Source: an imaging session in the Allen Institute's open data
# Deep visual cortex keeps different cells on for pictures, for spots and for an empty screen

Neurons in the visual cortex are often pictured as mostly silent, firing briefly when the right edge passes. In this mouse, about 450 µm below the cortical surface, a quarter of the detected excitatory cells did something else. They switched on when a certain kind of stimulus began, stayed on for minutes, and switched off when it ended. One group did this for flashed photographs. An almost entirely different group did it for flickering spots. A third, smaller group did it when the screen was blank.

The screen decided which group was on, and the mouse's behavioural state decided how strongly. The two influences could be separated because the animal happened to run through several changes of stimulus, and also started and stopped while the stimulus stayed the same.

## The circuit and the experiment

The cells lay in primary visual cortex, 434 to 514 µm deep, which most likely means layer 5. This layer receives input from the layers above and from the thalamus. It sends the results to other cortical areas, the striatum and the midbrain. Electrode recordings show that it holds the fastest-firing excitatory cells of the mouse visual cortex (Senzai and colleagues, Neuron, 2019).

The mouse was a six-month-old female whose excitatory neurons made the calcium indicator GCaMP6s, which brightens when a cell fires. Six planes were imaged six times a second for an hour, as part of the Allen Institute's V1 Deep Dive. Many cells showed up in several planes, so the 482 cell outlines amount to about 274 neurons, each counted once here. Of these, 243 were clearest in the upper three planes.

The mouse had no task and ran for 39% of the time. She saw five kinds of stimulus, each in two blocks:

- Drifting gratings that filled the screen.
- The same gratings in a 30° window.
- About six black or white spots on grey, rearranged three times a second.
- Natural pictures, also three a second: first a loop of 12, later a set of 118.
- A 30-second film, shown 30 times in all.

There was also one five-minute stretch of plain grey.

Activity is given as the percentage rise in a cell's fluorescence above its baseline, after removing the glow of the neuropil, the mesh of fibres around it. Background light is strong at this depth, so the percentages are small and useful mainly for comparison. Shaded bands and error bars in the figures are standard errors.

The ordinary visual responses were present. The film drove repeatable responses in 211 cells (77%), and the large picture set did so in 131 (48%). Full-screen gratings revealed tuning in 96 cells (35%) and small gratings in 60 (22%). Spots revealed a receptive field, the patch of screen that drives a cell, in 48 (18%). Of the 60 cells tuned to small gratings, 35 lost more than half their response when the grating filled the screen. This is the familiar suppression by a cell's surround, although the window seems to have been off-centre for many cells.

## 1. Three groups of cells hold their activity for minutes

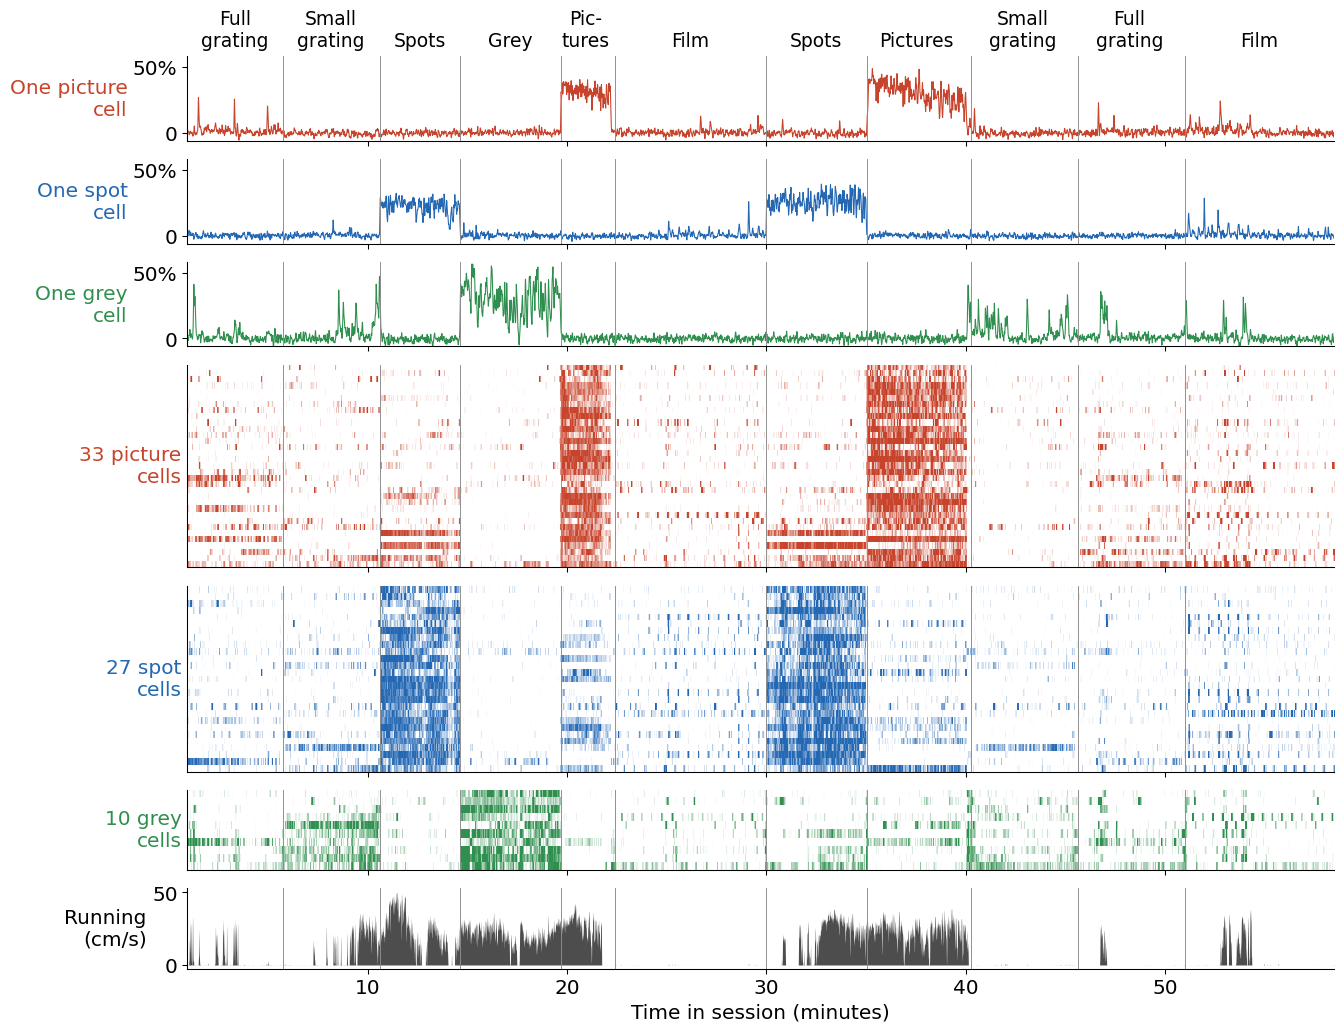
The figure shows the whole session, with three strong examples above all the members of each group, darker where they were more active. A cell counts as sustained if it stood clearly above its noise for more than half of a block. Thirty-three cells were sustained in both picture blocks, 27 in both spot blocks, and 10 on the grey screen. I call them picture cells, spot cells and grey cells. Together they number 67, or 24% of the population. The groups are the most active end of a continuum and need not correspond to cell types. Each kind of grating also sustained about a dozen cells in its first block, but only four or five in its second, when the mouse barely ran.

A typical picture cell was active for 93% of the five-minute picture block and under 1% of the grey period. The groups remained selective when only periods of running are compared. Picture cells then averaged 15% during pictures, 2.8% during spots and 0.3% on grey. Spot cells averaged 14% during spots, 2.5% during pictures and 0.1% on grey. Each group supplied 55 to 61% of the population's summed signal during its own stimulus.

Largely the same cells returned after about a quarter of an hour of other stimuli. Of 32 cells sustained in the first spot block, 27 were sustained in the second. For pictures the count was 33 of 53. Across all 274 cells during running, the pattern of activity correlated at 0.91 between the two spot blocks and 0.80 between the two picture blocks. Between a spot block and the picture block that followed two seconds later, it correlated at −0.05.

Three cells belonged to both the picture and spot groups, about the number expected by chance. The two groups therefore look independently chosen, with no sign that one excludes the other. Their members were scattered across the field of view without detectable clustering. Nor was membership entirely fixed. One cell fell from 11% in the first spot block to 2% in the second, while its response to pictures stayed at 25%.

Neuropil is an unlikely source, because neighbouring cells mostly behaved differently. A deliberately excessive allowance for it still leaves 25 picture cells and 21 spot cells.

The probable mechanism is broad tuning within a limited range of stimulus properties. A cell that responds to many large, abrupt changes will be driven again and again by a stream of photographs. A cell that prefers small isolated features will be driven by the spots. The slow indicator then merges these responses into a plateau, so a plateau need not mean evenly spaced spikes.

## 2. The groups hand over within about a second

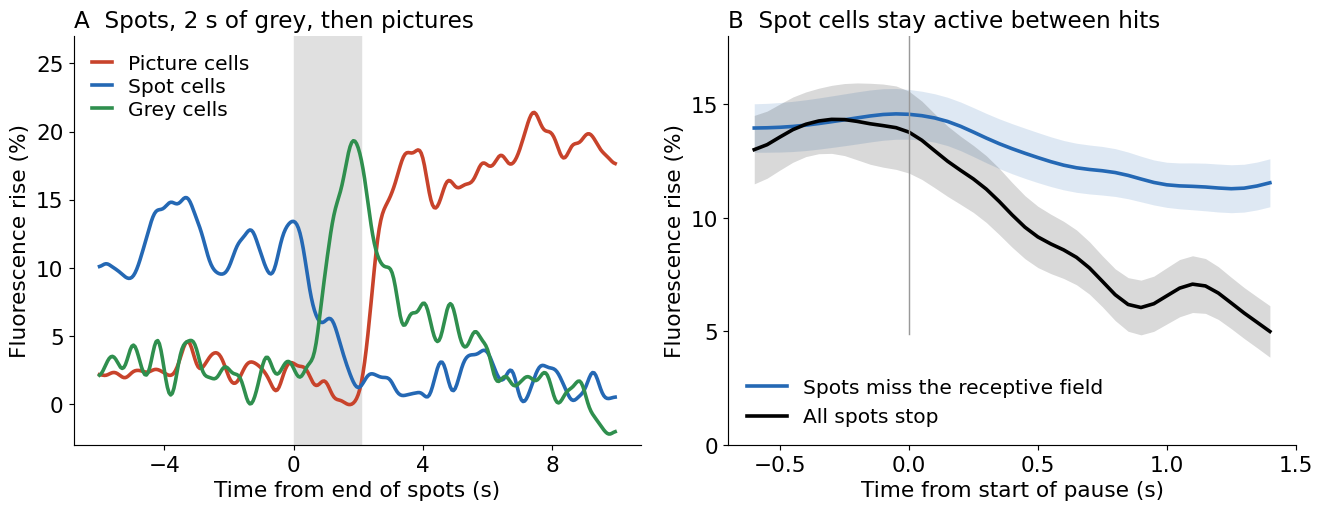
At one point the spots ended, the screen was grey for two seconds, and pictures began, all while the mouse kept running. The three groups came on in turn (panel A). The spot cells faded, the grey cells climbed to about 19%, and the picture cells took over.

Other block changes gave the same timing. Picture and spot cells reached half their plateau 0.2 to 0.4 seconds after their stimulus began. Grey cells needed 0.7 to 1.1 seconds after the screen emptied. All three groups fell by half 0.8 to 1.3 seconds after their stimulus ended, and much of that delay is probably the indicator's own decay. Running, slow drift and movement of the brain cannot plausibly produce three different time courses locked to the screen.

One second of population activity was usually enough to tell which of the six kinds of display was on. Patterns from earlier in the session identified later spots, pictures, film, full-screen gratings and grey 90 to 100% of the time, against 17% by chance, although grey was tested only within its one block. Small gratings were identified about 70% of the time. Stimulus category is known to be readable from mouse visual cortex (Esfahany and colleagues, eNeuro, 2018). Here the difference can be seen directly in single cells.

The quick collapse shows that these cells do not stay on by themselves once their stimulus has gone. Continuing input probably maintains these states, even if local connections amplify them.

## 3. Spot cells stay active when the spots miss their receptive fields

The sustained cells still carried detail. All 33 picture cells rose and fell repeatably with the sequence of pictures. Of the 27 spot cells, 24 had a localised receptive field, and they made up half of all the cells with one. A spot of the preferred shade at the best position added about 7 percentage points to a plateau of about 14.

Direct hits did not seem to account for the plateau, however. By chance, the spots sometimes missed a patch about 28° wide around a cell's receptive field for four patterns in a row, or 1.3 seconds. At the end of such a pause the cells still had 80% of their signal (panel B above). When the spots stopped altogether, which happened only twice, they had 45% after the same time. The difference ran in this direction in 22 of the 24 cells. A slow indicator cannot explain it, since the indicator is the same in both cases. Shifts of gaze moved the receptive fields by about one spot's width, but the cells still kept 76% when the eye was near its usual position.

Spot cells therefore seem to combine a sharp local response with a steadier drive from outside that patch. How far this drive reaches is unknown, because nearly every pause had spots just beyond the patch's edge. One guess is that the cells' long dendrites collect input from other parts of the visual map. Another is that spot cells with different receptive fields excite one another.

## 4. Grey cells are released when the screen empties

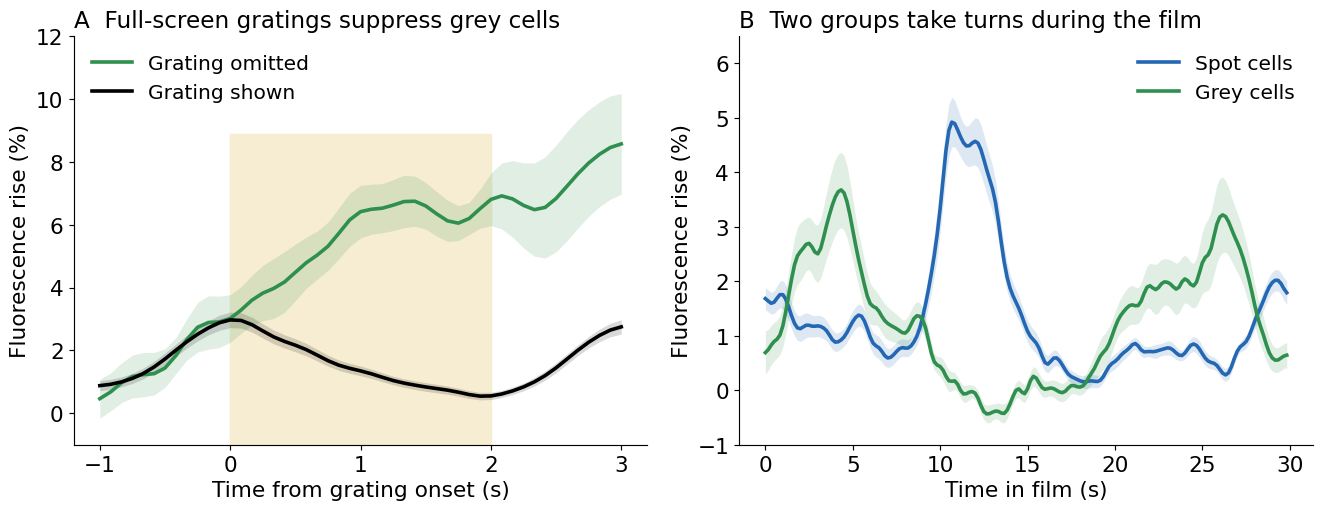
The ten grey cells, 4% of the population, averaged 13% on the blank screen. With the mouse still running, they fell to 1.1% during pictures and 1.4% during spots. A handful of spots on an otherwise grey screen was thus enough to remove about nine-tenths of their activity. In eight of the ten, fluorescence fell even before any allowance for the neuropil.

Gratings tested these cells independently (panel A). They began to recover in each one-second gap and were pushed down by the next grating. By the end of a full-screen grating they stood at 0.6%. On the eight trials when the grating was omitted, they kept climbing and reached 6.3%. Small gratings, which left most of the screen grey, suppressed them less: 3.6%, against 7.3% on omitted trials.

This changes how responses at the end of a stimulus should be read. A dozen or so cells in the whole population brightened reliably when a full-screen grating ended, and about half of them were grey cells. For the grey cells at least, the apparent response to the ending is a return to their normal activity. A brief rebound would have faded, whereas they were about as active in the last minute of grey as in the first (14% and 15%).

Cells suppressed by contrast are known in the visual system, typically at 1 to 5% of neurons. In cortex, many are inhibitory cells of the VIP class (Millman and colleagues, eLife, 2020). The cells here carry an excitatory genetic label. They may receive a steady drive that visually recruited inhibition overrides, or inherit the suppression from their inputs. If they project out of the area, they could tell their targets that little is on view. Part of the apparently spontaneous activity of this layer may therefore be a specific signal for blankness.

## 5. The film calls up the same groups, but only briefly

The film drove more cells repeatably than any other stimulus, yet no cell was sustained through either film block. This was partly because the mouse sat still for most of it. During the 70 seconds or so in which she ran, 13 cells were active more than half the time, against about 40 to 60 in equal stretches of spots or pictures. Even during running, picture cells averaged only 3.3% in the film, under a quarter of their level with flashed pictures. Natural content alone is evidently not what keeps them on. Abrupt replacement of the whole scene is a likelier trigger.

The spot cells did something unexpected. They came on together about 10 to 14 seconds into the film (panel B above). Of the 22 that responded to the film, 12 peaked around that passage, compared with 20% of other responsive cells. As a group they were more active there than in the rest of the film on all 30 showings. The grey cells were less active there on all 30.

Over the whole film, the average responses of pairs of spot cells correlated at 0.14, and those of pairs of grey cells at 0.26. Spot cells and grey cells correlated at −0.10 with each other. Pairs of picture cells gave only 0.05, and random pairs 0.01. The two groups defined with artificial displays thus modestly predicted which cells would act together, and which in opposition, in a natural scene.

My guess is that this passage contains small, changing features against a plain background. The film's frames were not available to check. The opposition could arise if spot cells recruit inhibition onto grey cells, but shared input of opposite sign would look the same.

## 6. The surrounding tissue settles in seconds, while the picture cells persist

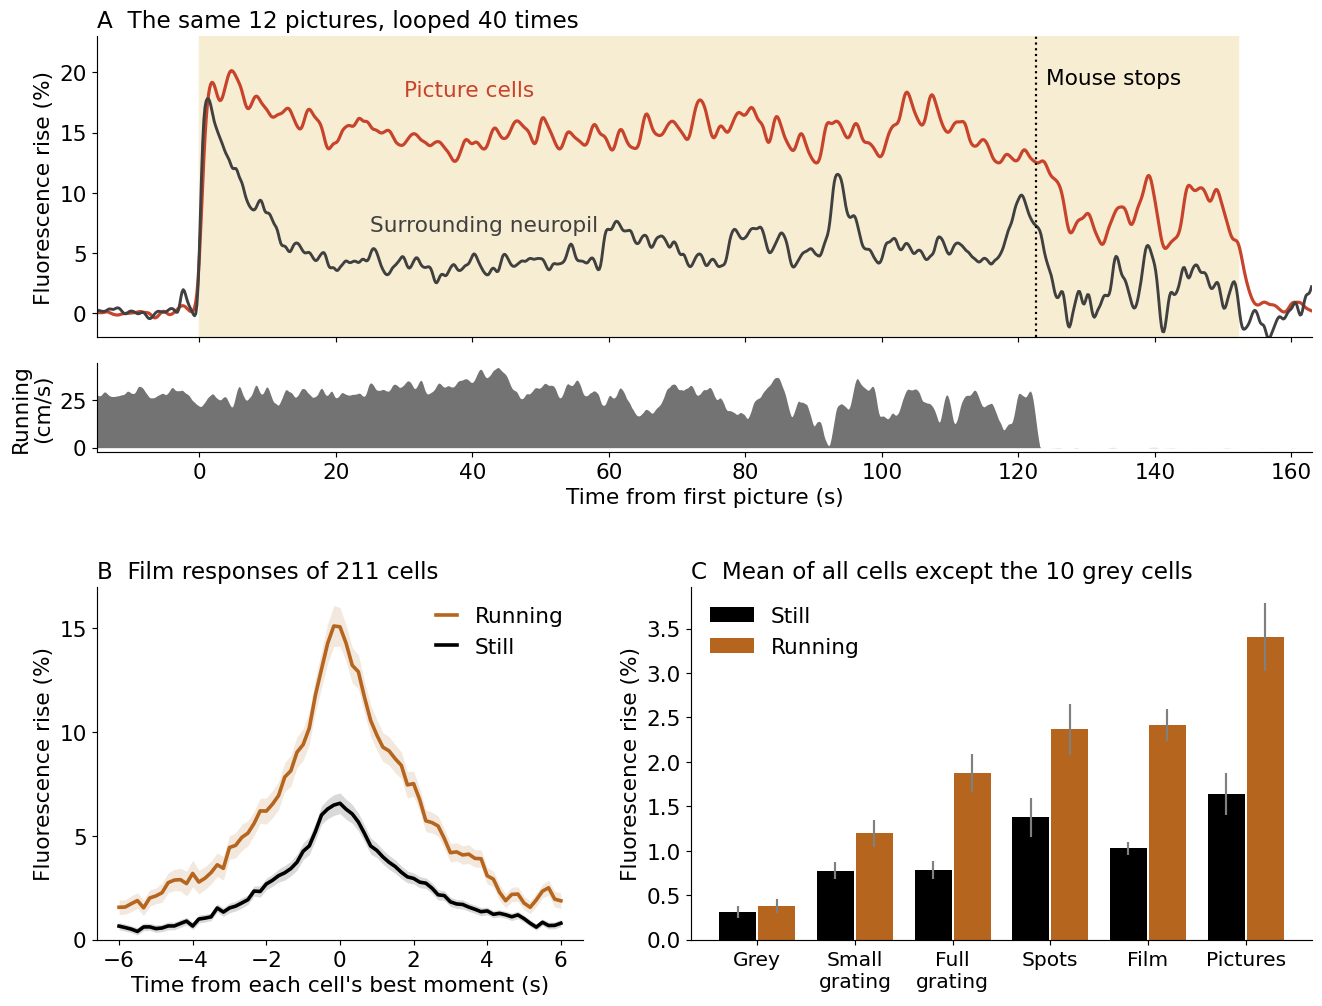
After five minutes of grey, the first pictures caused a surge in the neuropil (panel A). It averaged 15% during the first 3.8-second loop, then settled to a third of that with a time constant of about 6 seconds. The mouse ran at about 28 cm/s both before and after the pictures began. Her pupil grew by about 40% in area, however, so a jolt of arousal may be part of the surge.

The picture cells kept about 85% of their initial response through some thirty repetitions of the same twelve images. Cells picked only for their activity in the later picture block kept 86%, so this is not a result of how the group was chosen. Slower fading did occur. Picture cells lost 17% between the first and last quarter of the five-minute block.

A few other cells followed the neuropil's course. Seventeen responded to the first two loops and then fell to about a tenth of that level. Only eight pass under a stricter allowance for the neuropil, so their number is uncertain.

The neuropil mixes axons and dendrites from many sources. One reading is that a new stimulus first excites the circuit widely, and that synaptic depression or growing inhibition then leaves mainly the best-matched cells active. Changes in blood volume could also contribute to the neuropil's decline. A smaller surge opened the second picture block, so the effect is not confined to the session's first pictures.

## 7. Running roughly doubles the activity of the cells the screen has selected

Two minutes into the picture loop, the mouse stopped. The images carried on unchanged, but the picture cells dropped from 15% to 8% (panel A). Spot cells likewise averaged 14% during running and 9% at rest. The plateaus were weaker in a still mouse, but they did not disappear.

The film allows a comparison on identical frames, from one cluster of running bouts (panel B). At each cell's best moment, identified from the earlier film block, responses averaged 14% during running and 6% at rest. The timing was preserved and the whole response was scaled up about twofold. The factor was still 1.8 when the direction of gaze was roughly matched. Activity rose with running in 77% of cells.

Running did not switch on cells that the screen left quiet (panel C). On grey, the 264 cells outside the grey group averaged 0.4% during running and 0.3% at rest, although the only rest on grey was 34 seconds from the gaps between blocks. With patterned stimuli, the same cells were 1.5 to 2.4 times as active during running. The grey cells reached 13% on grey during running against 6% at rest, so with them included the population was about one and a half times as active during running even on grey. They showed a similar rise in the small-grating blocks, from 3% to 8%. For them, an empty screen behaves like a preferred stimulus.

Running cannot be fully separated from arousal, because the pupil was wide whenever the mouse ran. Even among film showings without running, a larger pupil went with more activity (rank correlation 0.62). The widest pupils at rest came with about two-thirds of the running response, and those pupils were still smaller than during running, so arousal could account for much of the effect.

Acetylcholine is a plausible mechanism. In other mice, cholinergic axons in visual cortex signal locomotion. Stimulating them does not drive cells by itself, but it enlarges the responses of layer 5 neurons (Yogesh and Keller, eLife, 2024). That matches the pattern here, though this session measured no transmitter.

## What this circuit seems to do

In this patch of deep cortex, the identity of the active cells reflects what kind of display is present, including an empty one, probably through simple properties such as contrast, feature size and abruptness. Fluctuations on top of that activity report particular spots and pictures. Behavioural state scales the whole signal by about two.

This is one hour in one mouse. Deep imaging favours very active cells, so the true share of sustained cells is probably below a quarter. The picture, spot and grey blocks also fell mostly during running, and the gratings and film mostly during rest, which made these three groups easier to see. Whether they have different inputs or send their axons to different targets remains unknown.

